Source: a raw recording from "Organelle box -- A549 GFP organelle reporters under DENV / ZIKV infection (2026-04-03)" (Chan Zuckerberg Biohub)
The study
Live A549 human lung adenocarcinoma cells, each well carrying one GFP-tagged organelle marker, were imaged in 3D every 6 hours on a spinning-disk confocal in two uninfected wells, one dengue-virus well and one Zika-virus well. The collection allows organelles to be compared across these conditions.

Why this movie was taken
It is one of 8 fields of dengue well C1 with this marker, not chosen for what it shows; it may be uneventful. Left panel: GFP-tagged LAMP1, a lysosome marker, as the archive's maximum projection (may not span the cells' whole depth), gamma 0.7, fixed contrast; the brightest parts can saturate. Right panel: label-free phase of the same field, one plane, reconstructed from brightfield. There are 4 frames, at 0, 6, 12 and 18 h after the first; 0.352 µm per pixel. Virus was added a few hours before filming; exact time and dose are not given. No channel reports which cells are infected. Cells can move, divide or detach unseen between frames. Bleaching, drift and focus are uncorrected. Fields of one well may overlap and are not independent replicates.

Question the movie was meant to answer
Do the distribution and brightness of LAMP1, and the cells' shape and number, change over 18 h in a dengue-exposed well, and if so how, compared with uninfected and Zika wells?

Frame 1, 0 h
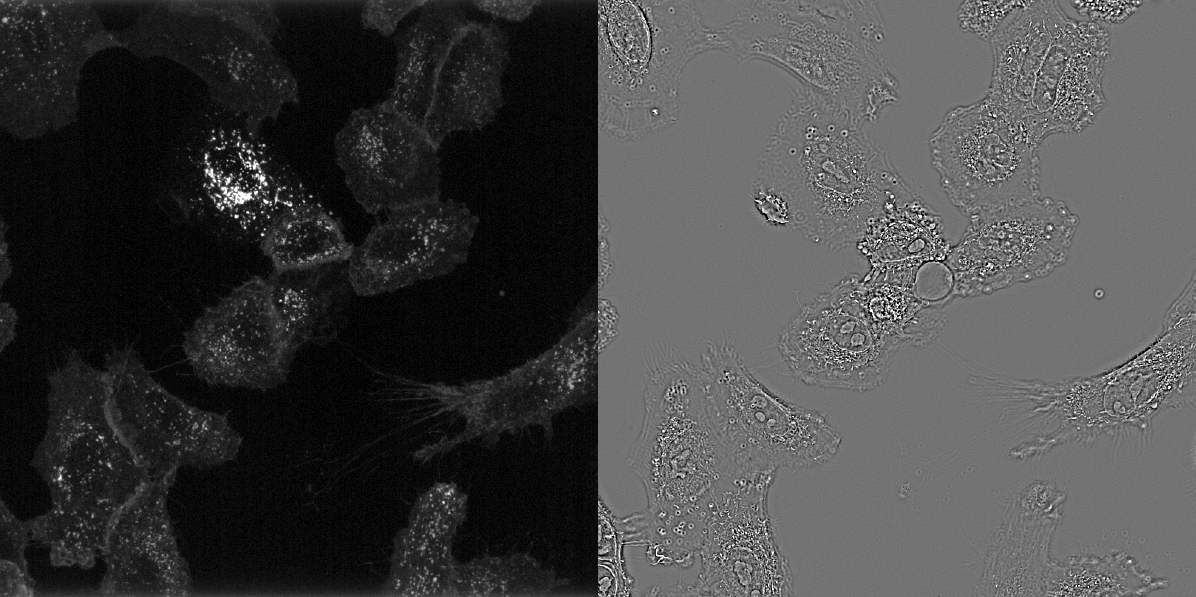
These A549 cells carry GFP-LAMP1, a glycoprotein of the late endosome and lysosome membrane. In other cells, new LAMP1 leaves the Golgi for these organelles directly or, mainly, by way of the plasma membrane (PMC13193097), and lysosomes travel on microtubules between the nuclear region and the periphery while digesting endocytic and autophagic cargo. Dengue virus exploits this pathway: in other work it enters by endocytosis, fuses mostly in late endosomes (PMC2592694) and then replicates on ER membranes. The film asks whether lysosomes or cell health change afterwards.

Most cells are spread and attached in small islands with open substrate between them. Their lysosomes are discrete puncta scattered through the cytoplasm, often denser beside the nucleus, which stays dark. Faint LAMP1 along cell edges, contacts and the long fibres of the cell at the right margin indicates a plasma-membrane pool. One cell has far brighter puncta ringing its nucleus, yet its outer cytoplasm and edge carry less diffuse LAMP1 than its neighbours. Higher expression alone should brighten the surface too, so its reporter is probably held in, or builds up in, lysosomes; infection cannot be inferred. A compact patch of lysosomes overlies a granular, refractile part of the central cluster. Beside it, a smooth, LAMP1-poor sphere about 14 µm across could be a large bleb, vacuole or dying-cell remnant. With virus added only hours ago, this is an early reference point, not an uninfected baseline.

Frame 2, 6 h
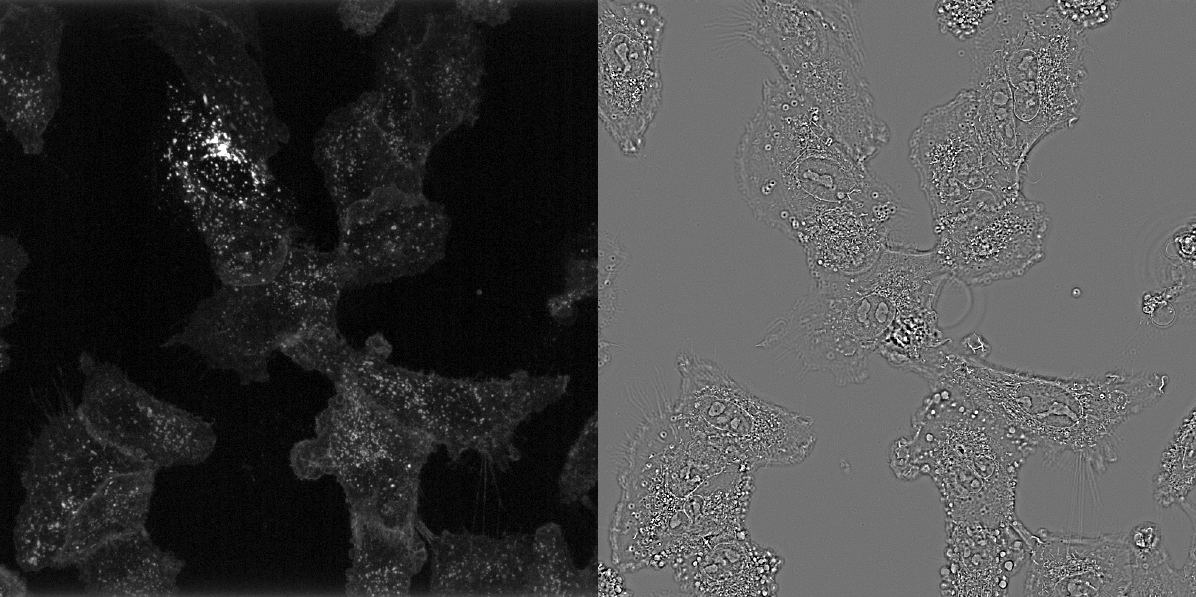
The cells are migrating and rebuilding their contacts, while their lysosomes stay scattered and discrete. Two well-spread cells now join the central cluster from below. One may be the cell formerly at the right margin, but a 6 h gap leaves its identity uncertain. Trailing retraction fibres fit adhesive migration.

In the brightest cell, LAMP1 puncta have shifted from a ring around the nucleus, densest on the side toward the cluster, to a dense cap on the opposite side, with others still spread outward. This may reflect dynein-driven transport toward the centrosome, though cell reshaping or nuclear rotation could contribute. Its neighbours show no shared clustering or brightening, so this is one cell's behaviour rather than evidence of a dengue response.

The LAMP1-poor sphere appears to have swollen from about 14 to 18 µm and become a faint, thin-walled outline, favouring a fluid-filled bleb or vacuole over a compact dying-cell remnant. A coarse granular body lies in or on the cell beside it. Rough material at the right margin contains LAMP1 puncta and bears a smaller thin-walled bleb with a faint LAMP1 rim, so it is probably a stressed or dying cell. Small rounded protrusions line several lower cells. Stress or ordinary blebbing could explain these as readily as infection.

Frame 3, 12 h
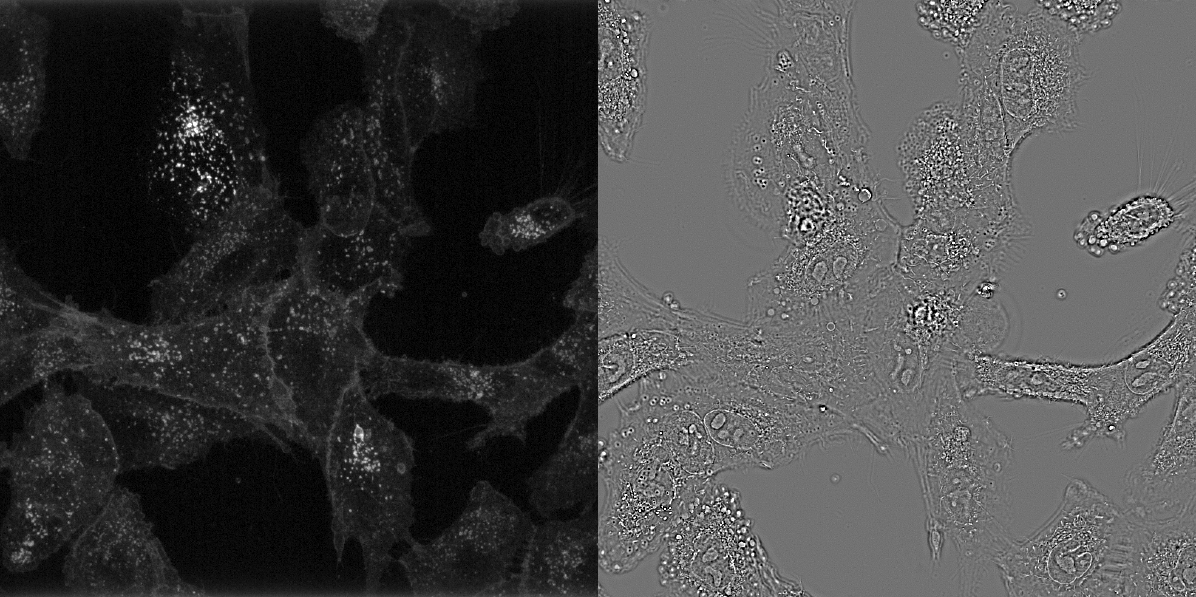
The cells are spreading and closing gaps. Broad cells now connect the central cluster to the left margin, with plasma-membrane LAMP1 tracing their overlapping edges and contacts. Motility and arrivals from outside the field can explain the crowding, and no division is visible.

Lysosomes form denser patches in several moderately expressing cells, including the broad left-hand cell, the tapered cell below the cluster and the elongated cell to its right. Some are newcomers, so this need not mean that their lysosomes moved in this interval. Dynein-driven transport is a likely way to build such patches, with cell elongation, nutrient state or infection as possible triggers. Many neighbours keep scattered puncta. The brightest cell retains its cap but has more dispersed puncta and a second, smaller cluster, so its polarization is partly reversible.

The tapered cell also has a lobed LAMP1-bright body with dark lumens, about 4 by 7 µm, far larger than its other lysosomes. It overlaps a rounded granular inclusion, so it is probably a phagolysosome or autolysosome holding bulky cargo. Larger granular bodies in or on two clustered cells have no comparable LAMP1 rim, perhaps because they are unfused vacuoles or surface debris. The smooth sphere seems to persist beside one, now about 19 µm across and still thin-walled.

On the right, a narrow cell has entered substrate that was empty at 6 h. Blebs cover one end, retraction fibres trail from the other and lysosomes gather between nucleus and blebs. It could be crawling, only partly spread or contracting. Widespread cell loss is not evident.

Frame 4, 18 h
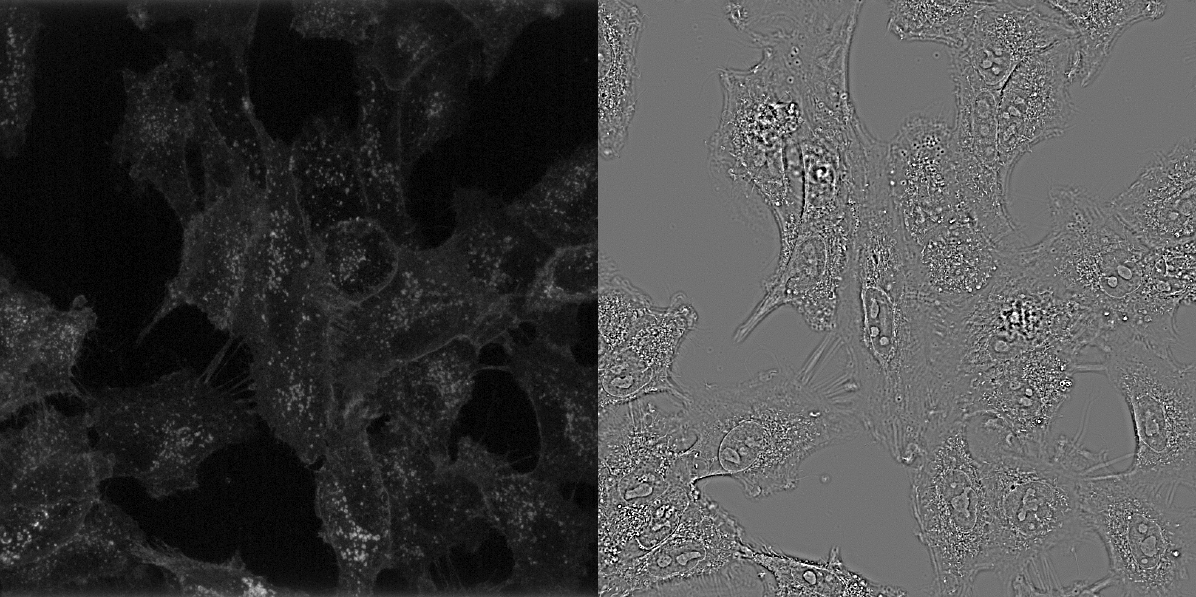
The cells keep migrating and exchanging neighbours, so the sheet is remodelled rather than lost. The broad bridge to the left margin has separated; fine retraction fibres now span the gap between a lower-left cell and the elongated central cell. On the right, spread cells fill formerly open substrate. The narrow blebbing cell is no longer recognizable there, and may have respread, moved or detached. The smooth sphere is also gone, its former place covered by cells.

The brightest LAMP1 cell can no longer be found. Departure or detachment would explain it, but a strip of cytoplasm with little diffuse LAMP1 and a few puncta remains near its former place, so displacement or loss of reporter is also possible. Bleaching alone is unlikely, because neighbours have dimmed only modestly. Elsewhere lysosomes remain discrete, some strung along the central cell's long axis, probably following microtubules, with denser patches in a few cells. Coarse, bright lysosomes fill parts of some cells at the lower margin. The mixture weakens the idea of progressive, shared clustering.

Granular bodies persist in clustered cells, with only loosely gathered LAMP1 puncta near them. Widespread death and general lysosome enlargement are not apparent by 18 h. In U2OS cells a dengue-protease reporter responded from about 8 h after infection (PMC9640912), so this film may reach active replication, but infection could still be sparse and none can be identified here.

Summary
A549 cells adhere, crawl and exchange contacts while LAMP1-bearing late endosomes and lysosomes are positioned inside them, by opposing microtubule motors according to other work (PMC9452499). At 0 h the cells form small islands with mostly scattered lysosomes, and a weaker plasma-membrane LAMP1 pool marks edges and contacts. By 6 h cells have joined the central cluster, and one exceptionally bright cell has changed its perinuclear ring of lysosomes into a one-sided cap. At 12 h broad cells bridge the gaps, several cells carry denser lysosomal patches, one holds a greatly enlarged LAMP1-rimmed body, and the bright cell's puncta have partly dispersed. By 18 h the left-hand bridge has opened, cells occupy the formerly empty right side, and the brightest cell's signal is gone. Most lysosomes remain discrete, with patches in only some cells. Migration and cell shape probably explain much of this rearrangement. Dengue enters through endosomes in other work (PMC2592694), but infection is not visible here.

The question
This movie answers the question partly. Lysosome distribution changes in individual cells (6 and 12 h), but no progressive clustering or enlargement is shared across the field by 18 h. LAMP1 does not brighten generally: median spot contrast falls by about 20% from 0 to 18 h, against about 20 and 30% in one field from each uninfected well, 30% in a Zika field and 10% in another dengue field. Bleaching, focus and crowding could all cause this shared dimming. The loss of one outlier between 12 and 18 h adds to it here. Cells spread, elongate and bleb, and their cover rises from about half the field to three-quarters or more, with apparently more cells. Cover also rises where gaps existed in uninfected and Zika fields. Arrivals cannot be separated from unseen divisions. Perinuclear lysosome patches, very bright LAMP1 cells and blebbing cells also occur without virus, so none marks infection. The Zika field has several compact clusters at 18 h, but single fields cannot establish a virus difference. No dengue effect on LAMP1, shape or number is detected; a small effect or one in a few cells is not excluded, since infected cells are unmarked and there is no pre-infection frame.

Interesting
1. Granular bodies differ in their LAMP1. A compact lysosome patch overlies one at 0 h, and a lobed LAMP1-rimmed body about 4 by 7 µm meets a granular inclusion at 12 h, whereas the large bodies at 12 and 18 h lack a comparable rim. They could be engulfed debris at different stages of lysosome fusion, or include autolysosomes, unfused vacuoles and debris on the surface. The differences are clear; identity and continuity are uncertain. Test with 3D membrane imaging, a pH-sensitive cargo dye, LC3 and annexin V.

2. The brightest cell's lysosomes form a ring, then a cap, then a looser cap (0–12 h), while its outer cytoplasm has less diffuse LAMP1 than its neighbours. Uninfected cells with the same bright, clustered puncta and dark cytoplasm show that virus is not needed. Altered LAMP1 delivery or turnover, slow GFP breakdown or a distinct clone could explain the contrast, and reversible motor-driven positioning the movement. Test with surface-LAMP1 staining, minute-scale imaging, centrosome labelling and dynein inhibition.

3. A smooth, LAMP1-poor sphere beside the central cluster appears to swell from about 14 µm at 0 h to 18 µm at 6 h and 19 µm at 12 h as its outline fades, and is gone by 18 h. It could be a fluid-filled bleb that swells then bursts or resorbs, or the ghost of a dying cell. Confidence is moderate for the swelling and low for the cause. Test with frequent 3D imaging, a membrane dye and a viability dye, comparing its frequency in uninfected wells.

